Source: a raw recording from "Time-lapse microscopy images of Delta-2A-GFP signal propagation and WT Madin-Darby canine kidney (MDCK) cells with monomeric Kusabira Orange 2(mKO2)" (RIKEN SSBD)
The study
The authors engineered cultured cells with a synthetic cell-to-cell positive feedback circuit. By design, Delta on one cell activates Notch on a touching cell, which then expresses Delta together with GFP (Delta-2A-GFP). A transcriptional cascade and Lunatic fringe were used to amplify the Notch response.

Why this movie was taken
It is one of three recordings; the others use wild-type mKO2 cells as a control, and Trigger cells in a row. Here circuit MDCK cells (dog kidney epithelium) are mixed with Trigger MDCK cells, inferred to present Delta constantly. Green: GFP, reporting circuit Delta expression. Magenta: mKO2, marking Trigger cells. Channel identities are inferred. There is no transmitted light, so dark areas may hold non-fluorescent cells. 97 frames, 20 min apart, 0 to 32 h; 0.8 µm per pixel (archive values; no printed clock or scale bar). Time since plating and any stimulus time are unknown. Frames are smoothed and background-subtracted one by one, which removes field-wide changes; magenta has gamma 0.75, the brightest cells are saturated, and fine green speckle is noise. Brightness cannot be compared between movies.

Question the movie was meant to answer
Does GFP in circuit cells change over time when Trigger cells are present, and if so, when and where relative to the Trigger cells?

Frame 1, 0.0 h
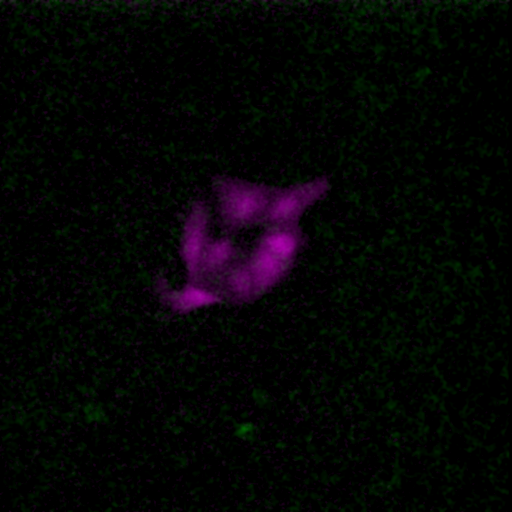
Delta and Notch are both membrane-bound, so this signal passes only between touching cells. In other systems, Delta on one cell exerts a pull on a neighbour's Notch, which is then cleaved and releases an intracellular fragment that turns on transcription. Natural circuits often make the activated cell lower its own Delta, so neighbours become different. Here the wiring is reversed: a circuit cell whose Notch is activated should make Delta, plus GFP as its readout, and could then activate the next cell. Lunatic fringe, which adds sugars to Notch and favours its response to Delta, and the transcriptional cascade should raise the gain. The experiment asks whether Trigger cells, as a constant Delta source, can tip resting circuit cells into this self-sustaining ON state.

At the start the circuit appears OFF. A cohesive island of roughly half a dozen or more mKO2-marked Trigger cells, some with tapered extensions, has no GFP above noise at its border. The few weak GFP spots lie well away from it, and could be leaky expression or debris. Circuit cells probably fill the dark surroundings, and perhaps the gap inside the island, but they cannot be seen. Either contact is recent, or the slow steps of transcription, translation and GFP maturation have not yet produced detectable reporter.

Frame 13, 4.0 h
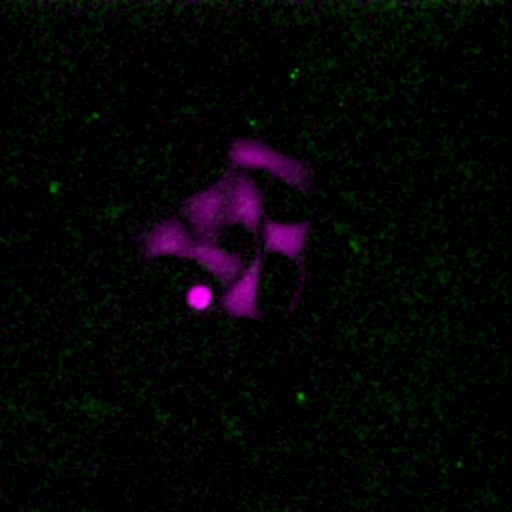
The Trigger cells are reshuffling their contacts while the circuit still reads OFF along their borders. The mKO2 cells stay roughly in place as a group but exchange positions. The compact island loosens, and by 3.3 to 4 h its cells are partly separated, some joined only by thin processes, probably adhesions stretched as neighbours crawl apart. Smooth, concave Trigger borders now surround new dark gaps, as if unlabelled circuit cells were wedged between them. If so, more circuit cells touch Delta than at the start, but with contacts that keep changing.

One peripheral Trigger cell draws in its process and by 4 h is a bright sphere. This is probably mitotic rounding, which concentrates mKO2 into a thicker cell, though dying cells also round up; daughters or fragments would decide.

No GFP above noise lines the Trigger borders or fills the gaps, and a lag of hours is plausible for a cascade. However, one faint cell-sized patch some 80 to 100 µm from the island brightens around 1.7 to 2.7 h and fades by 4 h, and another, 30 to 40 µm away, becomes detectable from 3.7 h. Neither touches a visible Trigger cell, so the circuit probably leaks weakly and, in one place, transiently.

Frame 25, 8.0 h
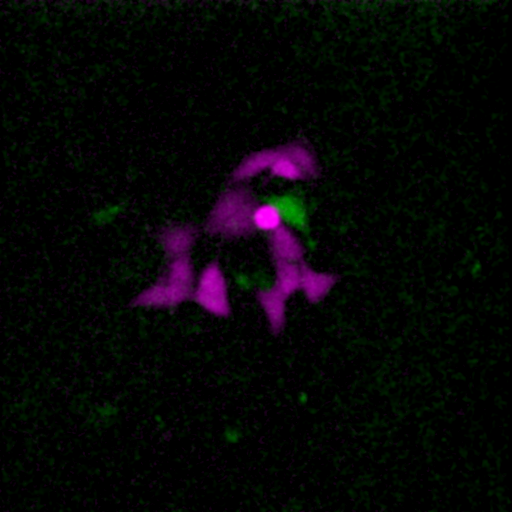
The first circuit cell to switch on strongly is touching Delta-presenting cells. Its GFP is faint beside a pair of rounded Trigger cells from about 5.3 h, clearly fills a cell by 6.7 h and is brighter by 7.3 to 8 h, when this cell is wedged among several Trigger cells. It lacks mKO2, so it is probably a circuit cell whose Notch has been activated by that contact. Rising GFP means Delta is being made too, and feedback may be adding to the rise, though Trigger Delta alone could explain it. By 8 h weaker GFP patches lie in the gap enclosed by Trigger cells, perhaps a second responder. The faint outlying patch, detectable before this responder, persists some 20 to 70 µm from the Trigger cells and stays much dimmer, suggesting leaky expression. No relay beyond the Trigger neighbours is visible yet.

Trigger cells are also dividing: the sphere seen at 4 h is two bodies by 4.3 h, other bright paired cells appear from 4.3 to 6.3 h, and most have respread by 7.3 h. This favours mitosis for much of the rounding, and both division and crawling remodel the contacts.

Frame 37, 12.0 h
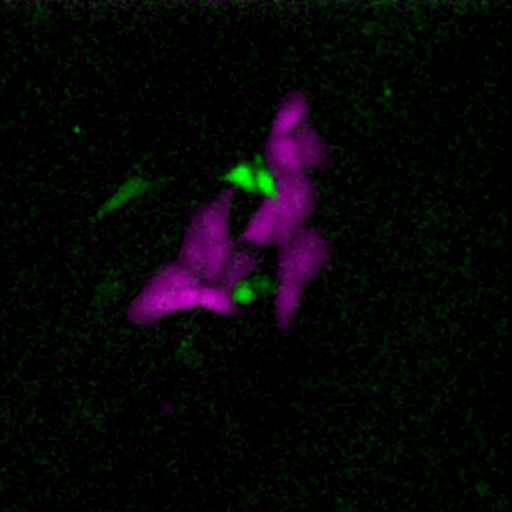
The first responder has carried its ON state through division: it rounds and splits into two GFP-filled daughters between 8.7 and 9.3 h. Rounding concentrates GFP and exaggerates brightness at that moment, but the respread daughters remain brighter at 12 h than their mother was at 8 h, so synthesis probably outpaces dilution. Inherited GFP, Delta and cascade factors could keep both ON, and the sisters could activate each other. However, Trigger cells still lie against or close to the pair, so self-sustained feedback is not isolated from continuing external Delta.

The second responder is now convincing. Its compact body brightens against a Trigger cell from 8.7 h, with a dimmer partner beside it.

The outlying GFP cell elongates and brightens modestly without visible Trigger contact. No GFP-positive chain links it to the island, so leaky expression is likelier than relay.

The long-rounded Trigger cell respreads after 9.3 h, arguing against death, though I see no clear daughter pair.

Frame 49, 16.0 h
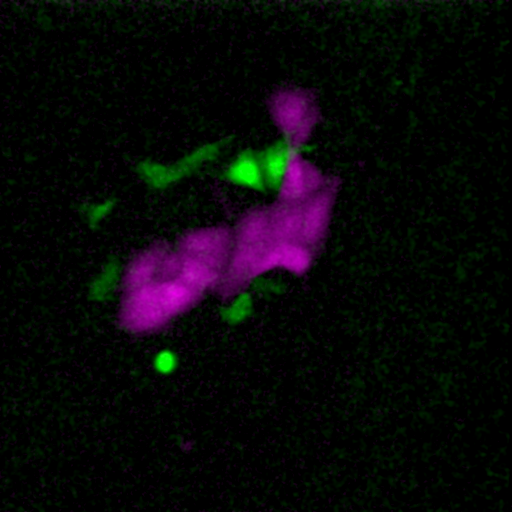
More circuit cells around the Trigger island are switching on, and GFP-positive cells keep dividing. A faint patch beside the island's outer end strengthens from about 14 h, and by 16 h it nearly abuts Trigger cells, consistent with Delta contact. A second cell just beyond the island rises from 14 to 15.3 h, then becomes a bright sphere. Rounding, probably mitotic, exaggerates that last jump, but the earlier rise suggests real synthesis.

The outlying GFP cell rounds at 12.7 h and separates into two GFP-positive cells by 13.3 to 14 h. One stretches toward the first-responder sisters, but since it was already ON, this is not evidence of relay.

Those sisters stay bright while spreading, and by 16 h one wedges between Trigger cells, renewing its Delta exposure. The second responder dims as it flattens and its Trigger contact loosens; thinning or weaker Notch input could explain this. Trigger cells meanwhile pack into a compact band, squeezing out gaps.

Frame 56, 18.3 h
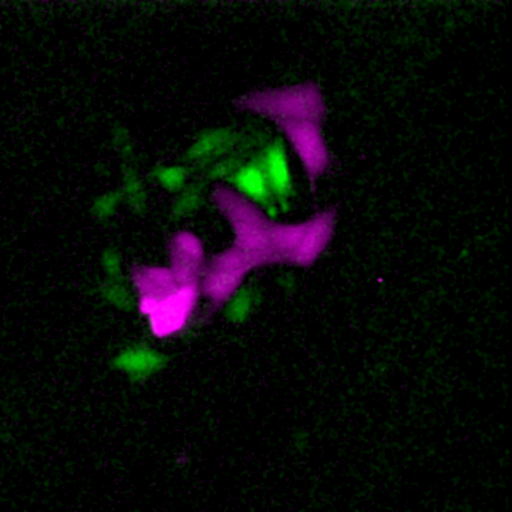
GFP-positive cells are becoming more numerous on the first responders' side, the first pattern here that could be relay. From 17.3 h, weak patches appear between those sisters and the outlying GFP cells, and farther out; by 18.3 h they form a loose cluster, much of it away from any Trigger cell. New responders could be receiving Delta from ON neighbours. However, the elongated outlier resolves into separate patches, so division, spreading or overlapping cells may explain some, as could earlier Trigger contact.

The Trigger band breaks apart, and a gap opens beside the sisters. They stay bright, consistent with feedback or simply stable GFP, but a neighbouring Trigger cell extends a process to their other side, so external Delta probably continues.

The GFP sphere respreads after 16.3 h and dims as it flattens, confirming that rounding exaggerated its brightness; no clear daughter pair follows. At the island's outer end, Trigger cells contract and pile up, with some rounding, perhaps mitotic.

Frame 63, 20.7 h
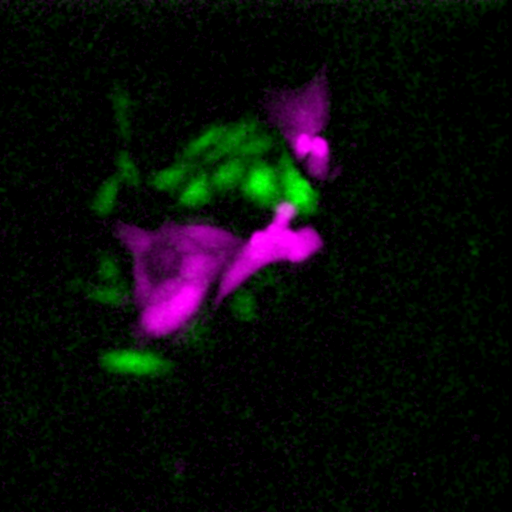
The circuit is now ON across a packed group of cells, the strongest hint so far of relay. The loose cluster beside the first responders fills into a nearly continuous GFP-positive patch of perhaps seven or more cells, with the cells between the sisters and the outliers brightening gradually from about 19.3 h. That rise continues after the Trigger process beside them withdraws by about 19 h, leaving a dark gap. Mutual Delta-Notch activation among ON neighbours would explain this, but with an hours-long reporter lag, earlier Trigger contact or crowding of already ON cells could too. Weak responders below the island stay dim despite lying near Trigger cells, so Trigger proximity alone does not set GFP level.

The outer sister slants toward the Trigger cells, and a Trigger protrusion reaches it by 20.7 h, renewing possible Delta input.

Several Trigger cells round up from 18.7 h, and paired spheres at 19 h suggest division; another becomes two-lobed by 20.7 h. The piled-up outer Trigger cells respread into a broad sheet.

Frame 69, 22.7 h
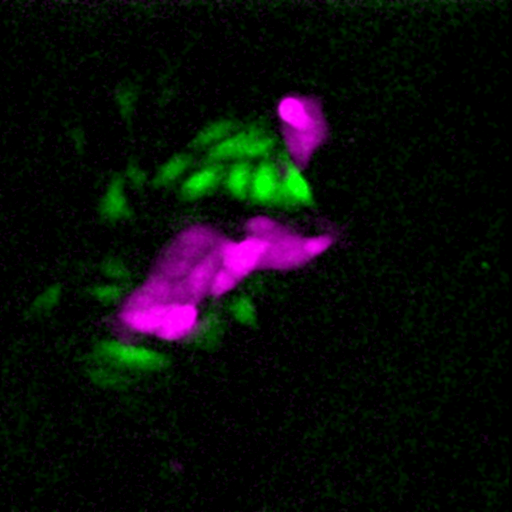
The ON state is holding across the cluster and strengthening in part of it, although most of its cells no longer visibly touch Trigger cells. The row facing the island resolves into four distinct GFP-positive cells, and the two inner ones brighten through 22.7 h. The Trigger protrusion touching the outer sister withdraws by 21.3 h, leaving a dark band between cluster and island. This fits neighbours sustaining one another through Delta-Notch, but stable GFP and cells packing into taller shapes could also contribute. The outer sister remains a poor test: the separate Trigger cells beyond the cluster press against it from about 21.7 h.

Contact-driven activation continues too. On the island's side away from the cluster, a new weak responder brightens steadily from about 21.3 h while lying within a few micrometres of the Trigger border. Elsewhere a second patch appears beside the bright cell at the island's outer end by 22 h, and another extends outward from the weak responders from 21.7 h. Relay, or migration or division of already ON cells, could explain those two.

The Trigger island compacts and its internal gap closes. The two-lobed Trigger cell respreads by 21.3 h, and rounding resumes at the opposite end of that group from 22 h.

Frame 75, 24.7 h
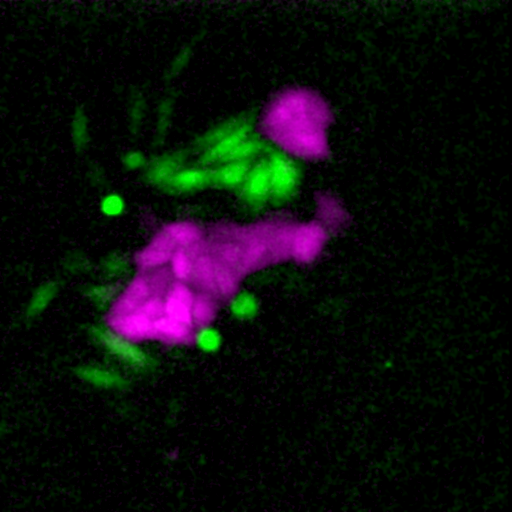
The ON state is reaching, weakly, into cells well beyond the cluster, on the side away from the island. Slender GFP-positive cells there become clearer from about 23.7 to 24 h, the farthest several cell lengths from any visible Trigger cell. Relay from Delta-expressing cluster cells would fit, but their dim GFP could also be leaky or carried out by migrating cells. The cluster itself stays ON across the dark band from the island, while the separate Trigger cells spread against its outer end and keep supplying possible Delta there.

On the island's side away from the cluster, the new responder against the Trigger border keeps brightening and nearly doubles its GFP from 22.7 to 24.3 h, before it changes shape. That slow rise probably is fresh, contact-driven activation. Its final jump to a sphere at 24.7 h, and that of the cell beside the cluster, are too abrupt for synthesis alone and are probably mitotic rounding. The older responder nearby rounds by 23.7 h, elongates through 24.3 h as if dividing, then dims without clearly separated daughters. At the island's outer end, the bright responder dims as it shifts against Trigger cells, so contact does not guarantee rising GFP.

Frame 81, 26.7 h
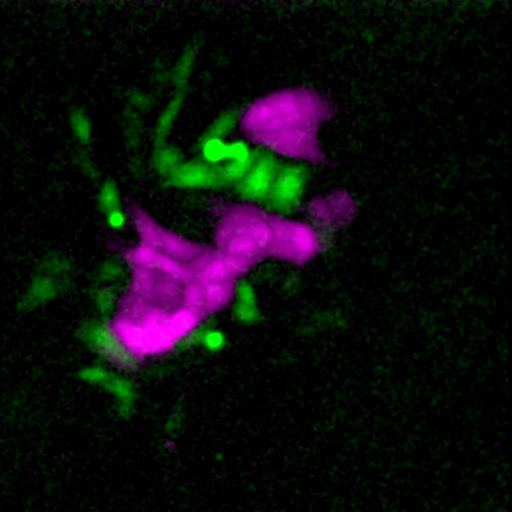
Division is now spreading inherited ON state as much as new signalling could. At least four GFP-positive cells split: the sphere beside the cluster and a dim cell at the cluster's far edge by 25 h, one at the island's outer end between 25 and 25.3 h, and the sphere against the Trigger island by 25.3 h. This confirms that the sudden spheres at 24.7 h were mitotic. The dim far-edge cell shows that weakly ON cells cycle too, so some distant dim cells may be daughters rather than new responders. The sphere beside the cluster leaves one spread daughter and one still round at 26.7 h, perhaps slow to reattach or dying. Paired spheres inside the cluster at 26.3 h probably mark another division, as synthesis could not brighten cells so abruptly.

On the cluster's far side, slender GFP-positive cells brighten and by 26.7 h form an almost continuous file from its edge. Relay fits, but migration or division of ON cells remains possible. Weak GFP also appears at the island's other end, touching Trigger cells, perhaps fresh activation.

The island thins internally from 26 h while Trigger cells extend toward the divided cell and bulge toward the cluster, potentially renewing external Delta and weakening the self-sustained test.

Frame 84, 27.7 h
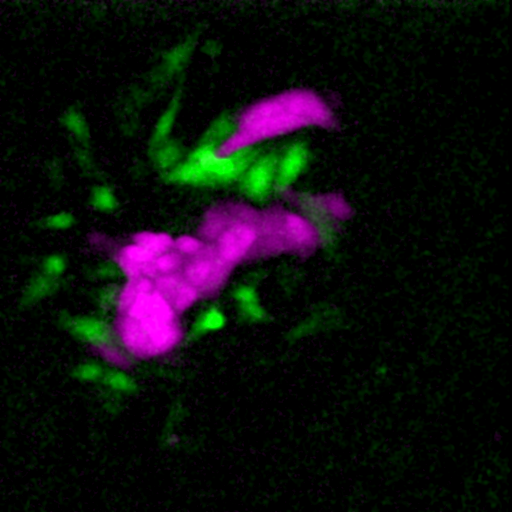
The ON cells are finishing division at very different speeds. Inside the cluster, the paired cells stay rounded and joined through 27.7 h, 1.4 h after they appeared, with GFP still concentrated in a compact two-lobed body partly covered by a Trigger process. Slow respreading or early death could explain the delay. The round daughter beside the cluster shifts about 30 µm from its sister within 20 min, as if still loosely attached, then respreads by 27.7 h, so slow reattachment now looks likelier than the death I suggested earlier. The sphere beside the Trigger island also begins to flatten.

External Delta is being redistributed. The separate Trigger cells peel away from the cluster's outer end while extending a process onto the new pair, so those cells are no test of self-sustained feedback. The outer cells stay bright, but one hour is too short to separate feedback from stable GFP.

The island contracts into a compact, lumpy mass from 27.3 h, closing its thin centre. Weak GFP strengthens slightly at its end nearest the cluster, among Trigger cells, consistent with contact-driven activation.

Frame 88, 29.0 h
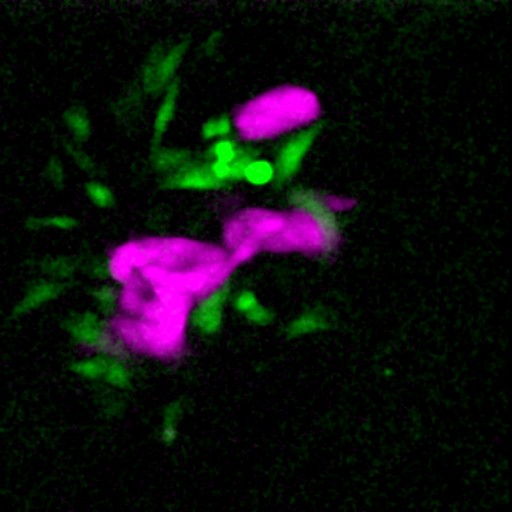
The ON cluster is expanding by division while one source of external Delta withdraws. A dim GFP-positive cell beside the separate Trigger cells rounds by 28.7 h and is two adjoining bodies by 29 h, probably daughters that inherit GFP, Delta and cascade factors. An inner cell of the row facing the island becomes a bright sphere only at 29 h, so this jump is probably mitotic rounding rather than new synthesis.

The rounded pair in the cluster centre is exposed from 28.3 h as the overlying Trigger process retracts. It is still two-lobed at 29 h, nearly 3 h after it appeared, whereas the first responder's daughters began to spread within about an hour. Slow reattachment or death remains possible, and its brightness says little about Delta-GFP synthesis while it stays round.

The cluster stays ON, but the Trigger cells remain close and the interval is too short to test self-sustained feedback. The sphere on the island's other side respreads against Trigger cells and dims as it flattens. The island thins to a narrow bridge as its cells pull apart, reshaping contacts without clear new activation.

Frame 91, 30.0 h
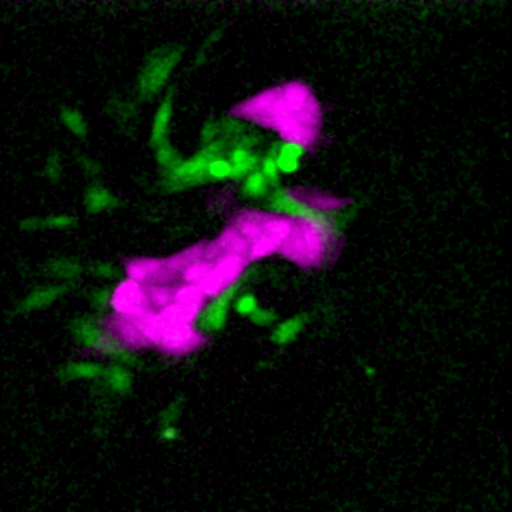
The ON state is passing into another round of daughters, so the cluster gains GFP-positive cells without needing new activation. The inner cell that rounded at 29 h splits by 29.3 h, confirming mitosis, and its daughters dim as they begin to spread. The outer sister rounds at 29.3 h and is a bright pair by 29.7 h. If I have tracked it correctly, it divides about 20 h after its own birth and is still strongly GFP-positive. Feedback could maintain that, but repeated Trigger contact could too: the separate Trigger cells already abut it as it rounds at 29.3 h and overlap its daughters by 29.7 h.

The dim daughters beside those Trigger cells flatten into a broad patch. In the central pair, one body dims and loses its round outline by 30 h, almost 4 h after the pair appeared, favouring slow reattachment, while the other stays round.

The island's narrow bridge thickens as its cells repack. At its end nearest the cluster, a GFP-positive cell brightens and stretches to meet the cluster, fitting Trigger-driven or relayed activation, though changing shape or overlap could contribute.

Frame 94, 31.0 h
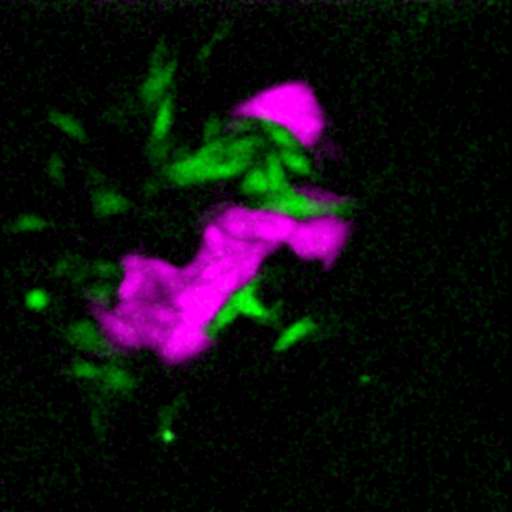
The newly divided ON cells are flattening back into the epithelium, and the cluster keeps its GFP. The outer sister's daughters lose their round shape by 30.3 h, then lie as two slender cells beside the separate Trigger cells. They dim abruptly as they spread, as expected if height rather than Delta-GFP synthesis set the earlier brightness. The remaining round cell in the central pair also flattens by 30.3 h, favouring slow reattachment over death.

Cells are still gaining or renewing Trigger contact. The GFP-positive cell between cluster and island extends along the island's border, while below it a round cell flattens by 31 h into a branched patch with its neighbour against Trigger cells. Both places could receive external Delta, so neither isolates feedback.

On the island's outer side, an elongated weak responder becomes a bright sphere only at 31 h, probably mitotic rounding. The far-side file thins where it joined the cluster, so any relay contact there may be temporary.

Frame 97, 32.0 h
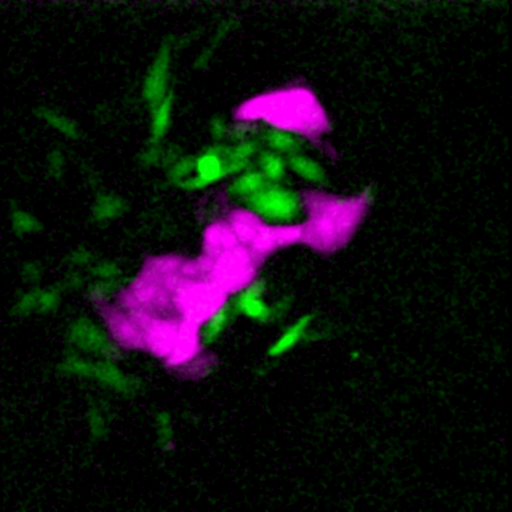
The circuit ends the recording ON in many cells, and division is still multiplying them. The sphere on the island's outer side becomes two-lobed by 31.3 h and spreads into two dim GFP-positive cells by 32 h, confirming mitosis. At the cluster's inner end, a bright sphere appears only at 32 h while the surrounding patch dims. One cell has probably drawn its GFP into a mitotic body, though its fate is not recorded.

The cell between cluster and island retracts its long extension and becomes a compact oval as a Trigger cell spreads alongside. Thickening probably explains much of its brightening, and it still touches Trigger cells.

Over 32 h, strong GFP appears first in a cell touching Trigger cells, then in a growing cluster and in dim cells several lengths away, but faint isolated GFP preceded it. Summed GFP rises about 2.6-fold from 16 to 24 h and only about 12% more by 32 h, so late divisions mostly share out existing signal, with synthesis slowing or nearly balanced by loss. The order fits Trigger-started activation with relay, but division, migration, leaky expression and recurrent Trigger contact mean self-sustained feedback remains unproven here.

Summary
Trigger cells, inferred to present Delta constantly, should activate Notch in the circuit cells they touch. Those cells then make Delta with GFP and could activate the next cell. At 0 h the Trigger island has no GFP at its border. Faint cell-sized patches lie away from it from the start, and an outlying GFP cell is detectable from 3.7 h. The first strong responder emerges beside Trigger cells from about 5.3 h and is clear by 6.7 h, a delay consistent with the cascade and GFP maturation, though when contact began is unknown. It divides by 9.3 h into daughters that stay bright. More cells around the island switch on by 16 h. From 17.3 to 22.7 h GFP-positive cells fill a cluster, most of it without visible Trigger contact, and dim cells appear several lengths away by 24.7 h, while another responder rises directly against Trigger cells from 21.3 h. Repeated divisions then multiply GFP-positive cells until 32 h, but summed GFP grows only about 12% after 24 h. Throughout, Trigger cells divide, crawl and repack, so Delta contacts keep changing. Mutual activation among ON cells fits this history, but inheritance, stable GFP and renewed Trigger contact also contribute or could.

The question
Yes: GFP rises over time, in more and more cells. Strong GFP appears first against Trigger cells (5.3 to 8 h), then around the island (16 h), in a cluster beyond direct contact (22.7 h), and in scattered distant cells (29 and 32 h). The movie answers when and where clearly, but why only partly. The order fits contact-started activation followed by relay. In the companion recording with wild-type mKO2 cells, circuit cells also become GFP-positive, so Trigger cells are not strictly required. There, however, the first lasting GFP cell appears at about 7 h some 70 µm from the labelled cells, few others follow before 22 h, dim cells near the wild-type group come only around 27 h, and at 32 h there are about 8 GFP patches rather than 18. Trigger cells therefore go with earlier and wider activation. That is one recording of each kind, brightness is not comparable, the labelled group is smaller in the control, and circuit cells that are OFF cannot be counted. Trigger cells also keep returning here, so feedback that sustains the ON state is not shown.

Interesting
1. Activation is lopsided. At 32 h most GFP-positive cells lie on the first responders' side and around one end of the island; the opposite side is nearly empty. Circuit cells could be sparse there, or relay could need early bright responders. GFP-positive cells in the wild-type control are mostly on one side too, so unevenness alone is no evidence of relay. The pattern is clear, the cause unknown. A nuclear marker in all circuit cells would decide.

2. Trigger contact does not set GFP level. Some responders beside the island stay dim from 18 to 22.7 h, while cluster cells away from it are brighter. Contact area, Notch or Lunatic fringe levels, or cell height could explain this; I am moderately confident. Clonal circuit cells with a volume marker and labelled contacts would test it.

3. Trigger cells also brighten: after undoing the display gamma, their median mKO2 rises about threefold from 0 to 32 h, with nearly a quarter of their area saturated at the end. Wild-type mKO2 cells show no comparable rise in their median, though they start brighter. If mKO2 expression is constant, Trigger cells may be packing taller or accumulating protein, and similar thickening could inflate GFP. The rise is clear, its cause a guess. Confocal height measurements and a constitutive second reporter in circuit cells would separate these.

